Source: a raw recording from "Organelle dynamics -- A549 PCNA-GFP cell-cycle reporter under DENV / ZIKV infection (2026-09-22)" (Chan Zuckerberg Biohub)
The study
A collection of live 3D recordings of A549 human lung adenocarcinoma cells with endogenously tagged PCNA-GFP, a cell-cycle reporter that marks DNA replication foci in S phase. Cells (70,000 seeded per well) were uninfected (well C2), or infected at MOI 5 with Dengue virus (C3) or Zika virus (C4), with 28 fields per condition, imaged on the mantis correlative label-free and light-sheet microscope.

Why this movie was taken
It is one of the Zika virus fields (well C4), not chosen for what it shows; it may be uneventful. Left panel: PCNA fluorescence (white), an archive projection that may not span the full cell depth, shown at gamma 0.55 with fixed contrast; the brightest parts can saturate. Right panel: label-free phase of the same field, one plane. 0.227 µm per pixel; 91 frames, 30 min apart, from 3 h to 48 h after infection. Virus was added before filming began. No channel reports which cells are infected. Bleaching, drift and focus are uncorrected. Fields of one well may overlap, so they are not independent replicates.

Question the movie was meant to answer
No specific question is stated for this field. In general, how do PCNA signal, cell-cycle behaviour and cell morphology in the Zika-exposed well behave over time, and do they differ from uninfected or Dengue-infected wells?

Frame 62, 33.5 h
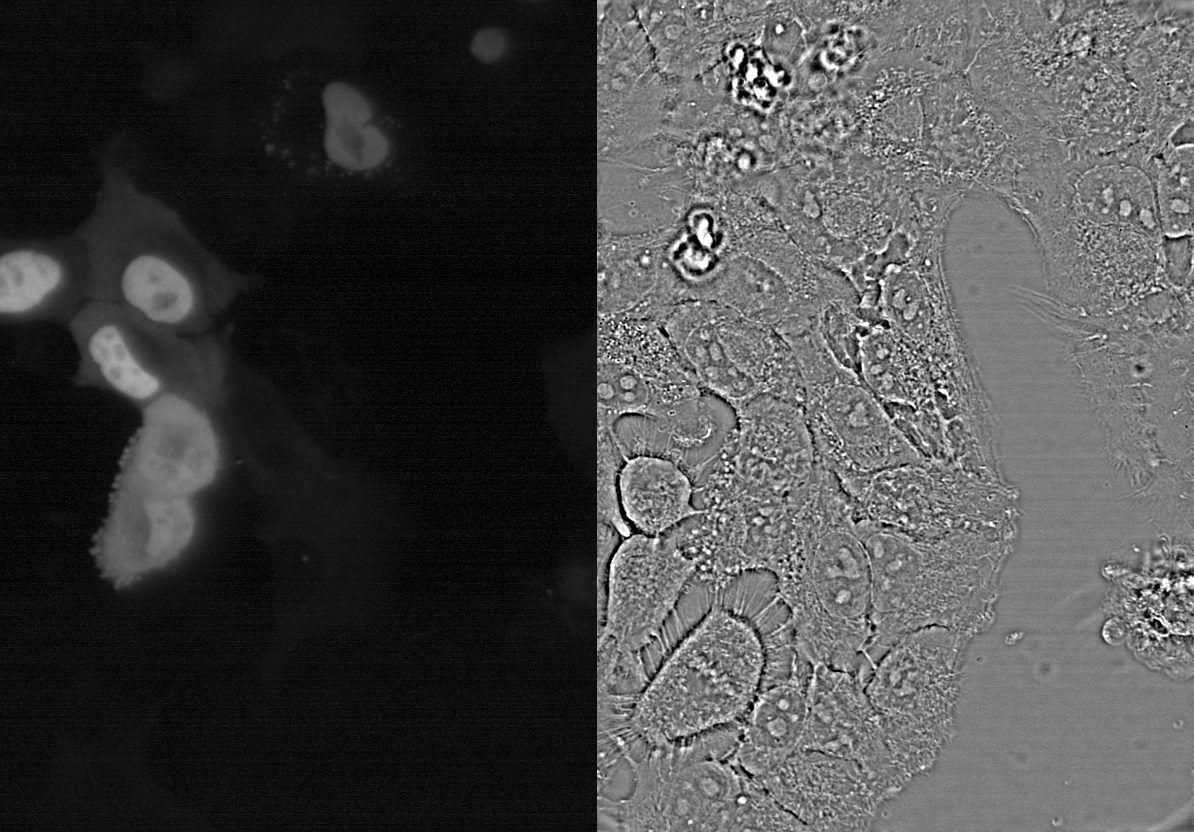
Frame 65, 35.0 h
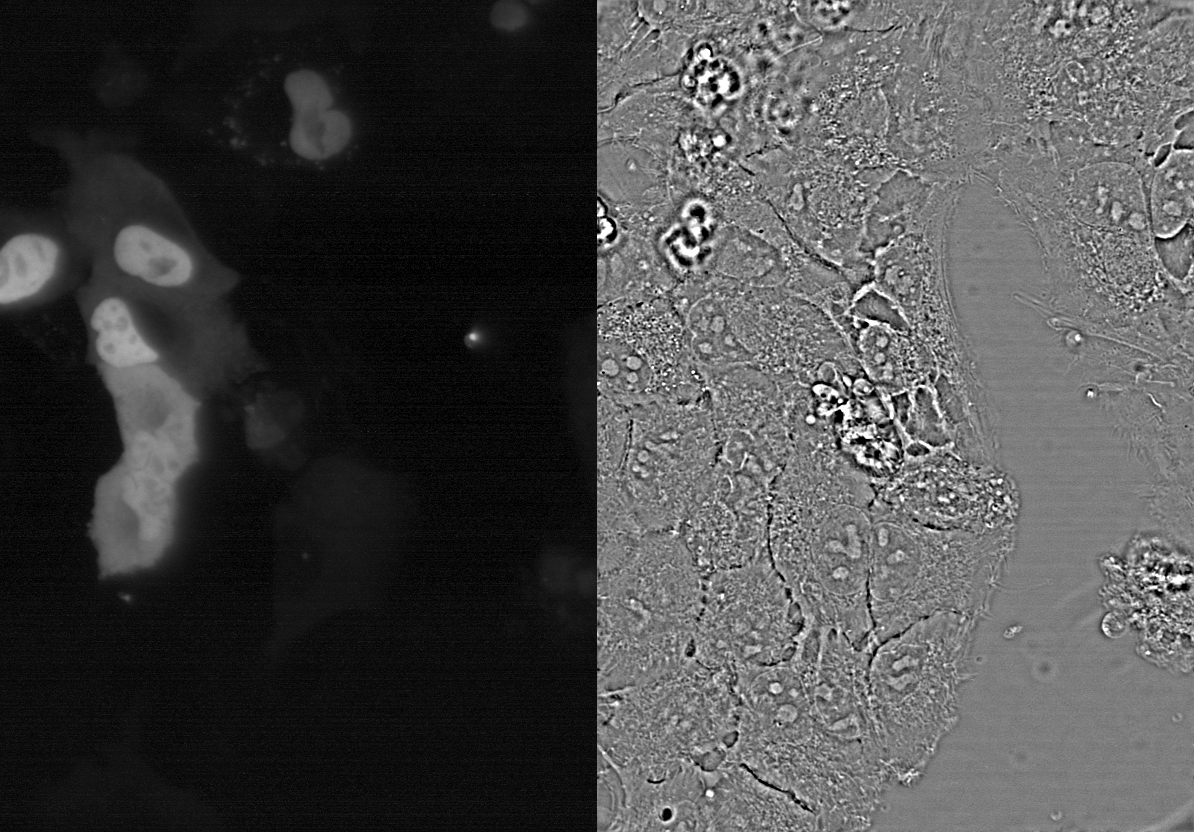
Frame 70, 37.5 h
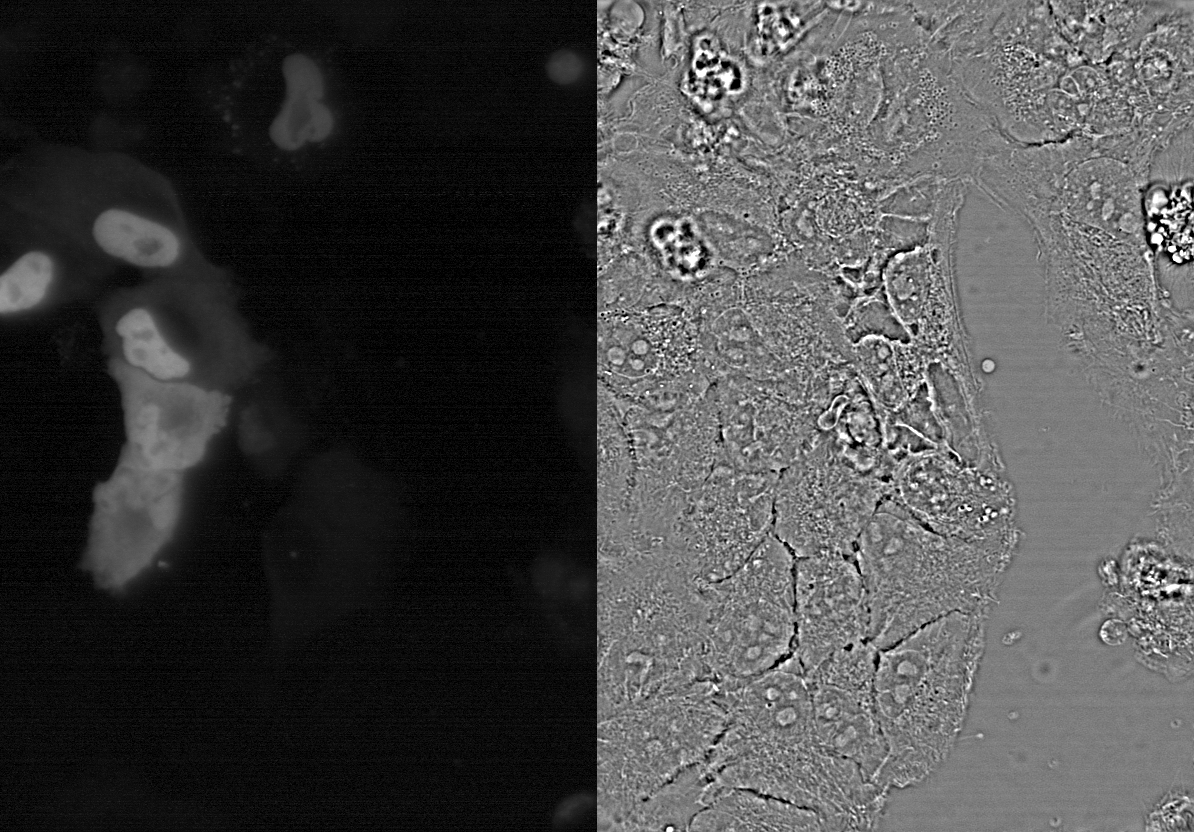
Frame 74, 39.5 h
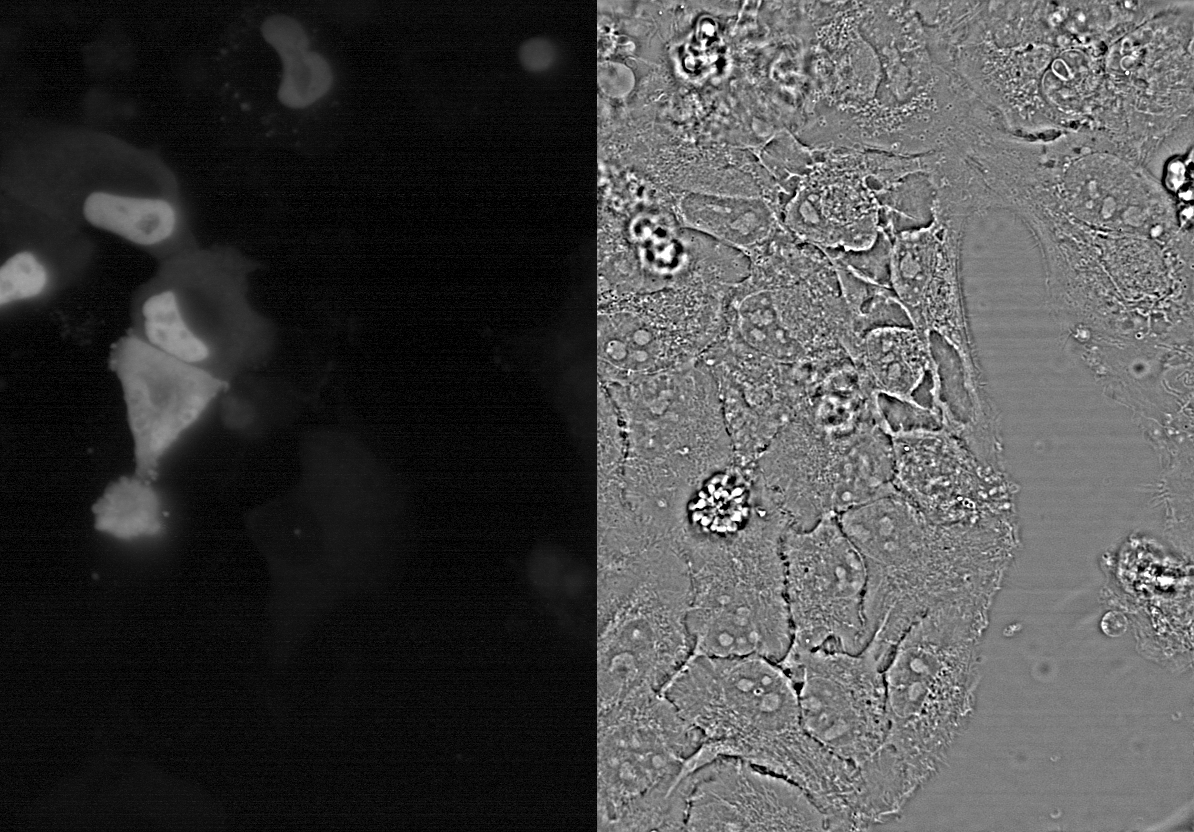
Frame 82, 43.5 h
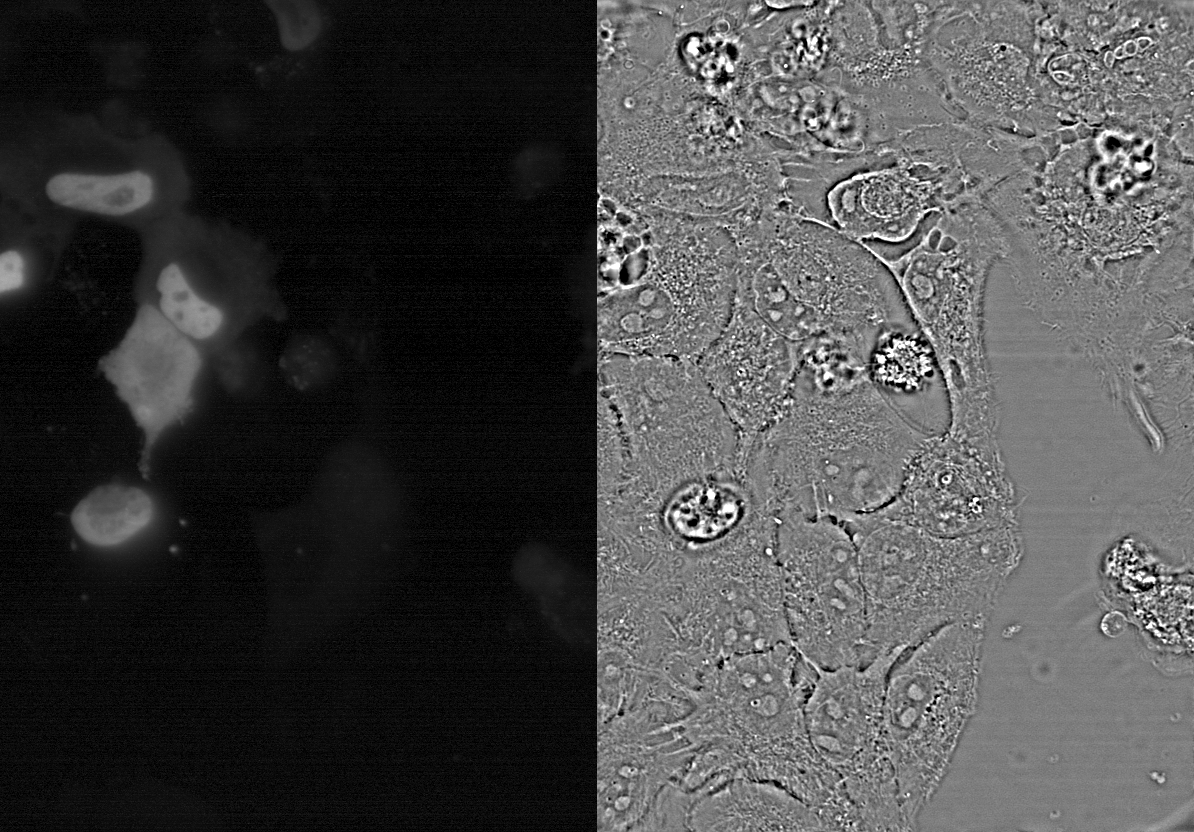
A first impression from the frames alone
Nuclear retention of PCNA fails only in cells that passed through a late mitosis; non-dividing PCNA-positive neighbours keep it. Seen: daughters born at 4.5 h and 12.5 h rebuild clear PCNA-rich nuclei within about 4.5 h. The pair separated by 32.0 h enriches PCNA only weakly in mottled, bent nuclei. The survivor drifts to nearly uniform PCNA by 41.5-48 h, while adjacent nuclei that did not divide stay strongly PCNA-positive to the end. Known: nuclei reassemble from ER membrane and nucleoporins after mitosis; flaviviruses remodel ER, and flaviviral proteases have been reported to attack nucleoporins. Inference: open mitosis may expose a defect that an already assembled envelope hides, so the trigger would be mitosis during infection rather than time after infection. A virus-independent faulty mitosis is equally possible with one pair.

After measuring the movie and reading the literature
Two Zika-well divisions gave daughters lacking nuclear PCNA
In a Zika-exposed well, two of six measured divisions after 27 hours gave daughters that did not keep the replication protein PCNA concentrated in their nuclei, too few to tell from chance, and no stain shows which cells were infected.

The first reader proposed that nuclear PCNA retention fails only in cells that divide late. The failure is real in this pair, but the rule is not supported: 2 of 6 measured late divisions in Zika-exposed fields failed, against 0 of 3 late and 0 of 5 total measured uninfected divisions. With these counts, chance is not excluded (p about 0.42 for late divisions). Infection, pores and import of another cargo could not be tested.

In the main film the pair separates at 32.0 h. Over two hours its nuclear/cytoplasmic ratio (about 0.9 rising to 1.6) is close to that of the pair born at 4.5 h (1.2-1.7). Then the early pair reaches 2.3-2.9 at four hours while the late pair stays near 1.5 and falls to about 1.0 from 38.5 h, as the sister rounds up and dies. Overlap in the projection and dying could account for part of this. The neighbours that keep PCNA were born at 4.5 and 12.5 h, so they too divided during exposure.

The cleaner case is in another field of the same well, 0124. A cell with strongly nuclear PCNA (3.4) divides at about 37 h. Both daughters have smooth oval nuclei, at first darker than cytoplasm (0.79 and 0.68). The right daughter equalises and stays near 1 for ten hours; the left could be measured only for the first hour or so. A binucleate neighbour that did not divide in the film stays at 2.7 and later 2.3. A projection would not readily make a spread cell's nucleus, with visible nucleolus-like bodies, darker than its cytoplasm.

Several results oppose a virus-and-mitosis reading. Four late divisions gave visibly nuclear PCNA, one with a ratio (1.6 at four hours) no higher than the main pair's. An uninfected pair shows the same bent, mottled, weakly enriched nuclei, one still about 1.6 at eight hours, and recovers on entering S phase. Uninfected interphase cells with cytoplasmic PCNA occur in both control films. In published dengue work, an NLS reporter still enters nuclei (PMC9640912).

The nearest known results are loss of nucleoporins in Zika infection (PMC7354628) and engineered import failure after mitosis (PMC11429855); in the latter, daughters lack nucleoli, so the 0124 daughters are unlikely to have a total block. What is new is only the observation of two such divisions in a Zika-exposed well. Virus-associated weakness of import or retention (about 35%) and virus-independent faulty division (about 35%) are equally likely.

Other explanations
1. Faulty division or aberrant daughters unrelated to virus, about 35%. FOR: an uninfected 0178 pair (about 17 h) has the same bent, mottled nuclei beside a dark cytoplasmic zone, N/C 1.4 at +1 h, 1.5 at +2 h, 2.3-2.4 at +4 h, 1.6 and 2.5 at +8 h, brightening only on entering S phase. AGAINST: it recovers; the 0124 nuclei look regular.
2. Dying cells, about 17%, as the whole account of the main pair. FOR: loss coincides with the sister's death and shrinkage of the survivor. AGAINST: the stall begins hours earlier; the 0124 daughter stays spread.
3. Low-PCNA G1/quiescence or altered PCNA retention, about 10%. FOR: an uninfected 0099 cell keeps nuclear PCNA below cytoplasm all film without dividing; a 0178 cell is largely cytoplasmic for about 18 h. AGAINST: most measured G1 daughters exceed 2 by +4 h.
4. Projection, thickness or overlap, about 3% overall. For the MAIN pair, rounded and overlapping cells in a projection could lower N/C and mimic part of the stall. For 0124 it is unlikely: the cell is spread and its nucleus is in the sampled depth (nucleolus-like spots visible). Undoing gamma with an uncertain black point changes ratio size, not which side is darker. No time averaging is known; excerpts were not relied on.
Total import block is disfavoured: nucleolus-like bodies form within 0.5-1 h, unlike the import-blocked daughters of PMC11429855.

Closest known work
Nearest for virus: PMC7354628 (opened by passages): Zika reduces TPR, Nup153 and Nup98 at 24 h and distorts the nuclear envelope; NS2B3 implicated. Same: a possible cause of poor import. Differs: fixed Huh7 populations; no daughters or PCNA in the passages read.
Nearest for the daughter phenotype: PMC11429855 (opened by passages): removing RanGAP1 or Nup93 before mitotic exit prevents nuclear accumulation of an NLS cargo in daughters. Differs: engineered, no virus; nucleoli absent.
PMC5180086 (opened by passages): live imaging of Zika-infected neural progenitors shows lagging chromosomes, micronuclei, multipolar division and progeny death. Differs: H2B marker; no nuclear retention measured in passages read.
PMC3966871 (opened by passages): dengue-infected A549, 28 h; no protein found to fall significantly in nucleus while rising in cytoplasm. Counts mildly against a general redistribution.
PMC9640912 (opened by passages): an NLS reporter enters nuclei during dengue infection; counts against a general import block.
PMC13327547 (abstract only): progerin remodelling shaped by division and NUP153. PMC5303270 (abstract only): Zika centriolar and spindle-position defects.
Left as new: two live divisions in a Zika-exposed well followed by lasting loss of nuclear PCNA excess, one from the first post-mitotic frame. Its link to Zika is not shown.

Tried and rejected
Threshold segmentation cannot follow nuclei with N/C near 1, so discs and ellipses were used. First coordinates for several divisions were wrong through display rescaling and redone. Discarded as misplaced on overlays: main upper daughter frames 60, 71-73 in a check (remeasured); frame 70 in a check (2.32) has one cytoplasm disc on background, valid pair about 1.4; main lower frame 60 (2.54) likewise; main frame 67 upper (1.63) and 0124 right frame 72 (1.65) each have one edge disc, ellipse value 0.98; 0124 left discs in a check (1.12-1.64) at cell edge, ellipse values 0.68-0.79 used, with ring interquartile ranges that overlap the nucleus value. The 13.5 h division in 0035 has one misplaced nuclear disc at +4 h.
Control follow-up is shorter: one division to +8 h, three to +4 h, one only to +2 h. Several late divisions in 0178, 0099 and 0107 were seen but not measured. A pale nucleus in 0107 (frames 84-91) arose without a seen mitosis and was not counted. Point placement was not blinded.

